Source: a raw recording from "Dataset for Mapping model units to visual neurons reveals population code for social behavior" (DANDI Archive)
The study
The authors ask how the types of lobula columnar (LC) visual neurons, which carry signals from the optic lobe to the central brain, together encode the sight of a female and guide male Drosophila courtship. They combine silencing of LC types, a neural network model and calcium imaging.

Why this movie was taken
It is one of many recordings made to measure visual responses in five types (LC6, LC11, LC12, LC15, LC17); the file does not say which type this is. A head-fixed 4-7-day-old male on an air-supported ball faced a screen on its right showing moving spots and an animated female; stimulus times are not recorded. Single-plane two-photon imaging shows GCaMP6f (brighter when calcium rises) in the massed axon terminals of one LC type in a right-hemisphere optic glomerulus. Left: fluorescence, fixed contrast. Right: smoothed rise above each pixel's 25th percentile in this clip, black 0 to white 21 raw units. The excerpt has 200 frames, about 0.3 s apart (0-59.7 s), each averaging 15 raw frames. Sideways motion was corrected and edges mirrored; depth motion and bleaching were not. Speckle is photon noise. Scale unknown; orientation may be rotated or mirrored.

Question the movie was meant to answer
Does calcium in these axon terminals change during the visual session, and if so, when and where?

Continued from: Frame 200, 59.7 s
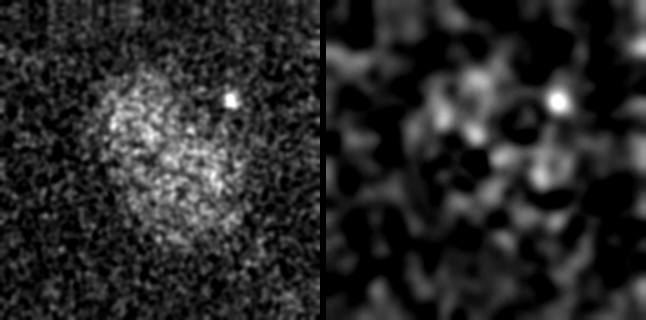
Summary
LC neurons carry visual signals from the lobula to an optic glomerulus, where depolarised axon terminals admit calcium and release transmitter. GCaMP6f reports that presynaptic calcium, pooled over many axons. Here the terminals stayed near rest for most of the minute, with three brief rises that involved most of the glomerulus. The first reached about 14-18% at 7.5-7.8 s and was back at rest by 9.0 s. The second was about 11% at 13.5 s and faded by 14.7 s. The third began at 59.1 s and still stood about 13% above rest when the clip ended at 59.7 s. The first and third came with brain movement, the third with the largest displacement of the clip. Compact local patches, such as those at 4.5, 23.7, 31.2, 39.9, 41.1 and 45.0 s, lasted single frames and fit photon noise. The low spells at 13.8-18.3, 24.0-28.2 and 34.5-38.7 s were steps across the whole field that changed the terminals and their surroundings equally, so they are background and not calcium.

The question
This movie answers only partly. Calcium in the terminals probably changed weakly and briefly, and the changes were spread through the glomerulus rather than confined to one part. The 13.5-14.4 s rise is small but comes without an obvious movement; those at 7.5-7.8 and 59.1-59.7 s are larger but cannot be separated from depth movement, although the loss of the farther spot preceded both. No strong, sustained response occurs: in three other recordings of this set, terminals rise by about 25-105% at their peaks, often for 1-2 s. Without stimulus times or the LC type, neither the rises nor the quiet can be tied to vision, so this is not evidence that the cells ignore the female.

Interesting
1. The background steps down and up at intervals of about 5 s from 13.5 to 39 s. Stray light from the stimulus screen is a likely cause (moderately sure), in which case the steps could help recover the missing stimulus times. The 13.5 s rise begins with one step, but the other steps bring no clear rise. Comparing the steps with the screen log would test this.

2. The brain may move when the male walks or grooms. It slips sideways at 6.6-6.9 s and far more at 58.2-59.7 s, and the two outside spots tend to change in opposite directions, as a tilting or shifting plane would make them. The link to behaviour is a guess, and either movement or a visual response to what provoked it could raise the terminals' signal. Body video with volumetric imaging and a calcium-insensitive red marker would separate these.

3. The terminals gave no reliable sign of separate subregions. In most LC types each axon spreads boutons through the whole glomerulus (PMC5293491), and the LC6 glomerulus lacks obvious retinotopy (PMC7744102), so a diffuse lift is the expected form of a response. Sparse labelling with repeated, timed stimuli would show whether single axons respond differently.

